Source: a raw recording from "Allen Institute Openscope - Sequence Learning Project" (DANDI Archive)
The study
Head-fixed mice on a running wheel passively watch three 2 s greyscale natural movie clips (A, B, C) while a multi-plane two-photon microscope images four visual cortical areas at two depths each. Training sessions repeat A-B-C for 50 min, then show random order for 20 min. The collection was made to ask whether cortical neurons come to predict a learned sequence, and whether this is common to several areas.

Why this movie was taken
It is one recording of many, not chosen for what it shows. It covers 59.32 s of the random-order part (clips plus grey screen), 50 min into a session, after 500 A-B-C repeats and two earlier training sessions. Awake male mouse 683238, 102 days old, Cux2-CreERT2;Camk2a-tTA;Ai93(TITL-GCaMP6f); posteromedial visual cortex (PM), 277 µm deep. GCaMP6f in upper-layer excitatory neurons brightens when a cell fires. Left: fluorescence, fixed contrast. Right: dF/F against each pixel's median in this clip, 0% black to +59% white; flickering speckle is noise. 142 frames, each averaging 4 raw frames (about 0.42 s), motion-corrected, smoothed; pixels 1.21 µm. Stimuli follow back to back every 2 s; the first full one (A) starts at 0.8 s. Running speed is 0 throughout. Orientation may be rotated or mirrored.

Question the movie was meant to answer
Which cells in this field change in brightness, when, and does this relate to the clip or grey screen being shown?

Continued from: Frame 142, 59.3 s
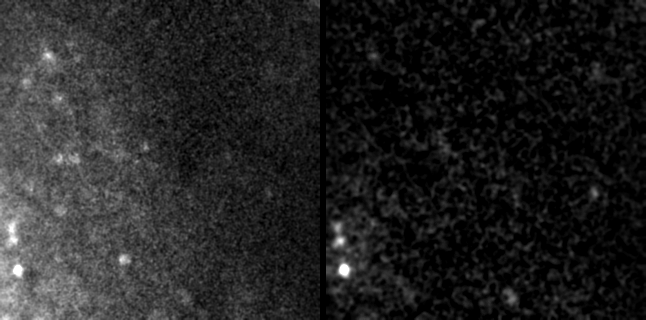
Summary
In layer 2/3 of PM, visual and local inputs make excitatory neurons spike; calcium enters and GCaMP6f brightens, then fades as the cell clears calcium. Firing was sparse and moved between small, changing groups while most labelled cells stayed quiet. Some responses were brief: a central cell was intense at 27.8 s and much dimmer by 28.6 s. Others were prolonged: a bottom-edge cell stayed intense from 3.4 to 6.3 s, and a low edge cell was active from 51.7 to 54.7 s, probably through repeated spiking. A small round cell beside the large upper cell saturated the dF/F display from 39.1 to 40.0 s. Grey screen did not silence the field: several cells fired strongly from 27.8 to 30.7 s and at 41.7 to 42.9 s. But somata were silent and neuropil lowest in the grey from 48.9 s. In the C that followed, five scattered cells became active between 51.3 and 51.7 s. The clip ended with the low edge cell bursting again, early in another C, at 59.3 s.

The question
Largely yes, for a few cells. One bottom-edge cell was clearly active only in C (15.6, 17.7, 39.5 and 51.7 s), weak in the C at 56.9 s and absent at 22.9 s. A compact upper cell fired in the first frame after four of ten A onsets (10.9, 13.0, 21.0, 47.1 s). A cell lower on the bright side fired more than 1 s into five of ten A clips (5.9, 10.1, 12.2, 14.3, 22.3 s). A low edge cell fired early in each of the last four C clips, but also at 35.8 and 44.2 s. Nine of 45 cells followed the stimulus order better than 99% of shuffled orders, where fewer than one is expected. Responses were missed on many presentations, as in the sparse, stochastic movie responses known from V1 [PMC8397750]. Most other activity, and all strong firing in grey, has no shown clip drive. One minute cannot separate clip content from prediction of the learned sequence. Uniform brightness changes follow the stimulus even in unlabelled tissue and are probably screen light; only a few frames show signs of a focal shift.

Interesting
1. The compact lower cell is bright at rest yet has real transients, the largest from 7.2 to 9.7 s (about 28% dF/F). Its modest rises from 4.6, 7.2, 32.4 and 43.8 s came during B or at its end, so it may be a weakly B-driven cell with high sensor expression or raised resting calcium. Confidence is fair for the transients, low for the cause. A z-stack showing nuclear filling and many more B repeats would help.

2. Neuropil fell about 10% below its usual level at 49.2 to 50.1 s in grey, then rose 6% above it as C began, before five cells fired. This could be return of visual drive or release from low arousal in a stationary mouse; earlier grey periods were not as quiet. Confidence is moderate for the change, low for the cause. Pupil size and the simultaneous recordings from other areas would test it.

3. A cell near the top of the bright side responded about 0.4 s into two B clips (43.3, 45.4 s). In a recording of the same plane two days earlier, the cell at the matching position fired about 0.5 s into six of ten B clips, so its tuning may last across days with changing gain. Confidence is moderate, since the cell was matched by position only. Registering all sessions would test it.

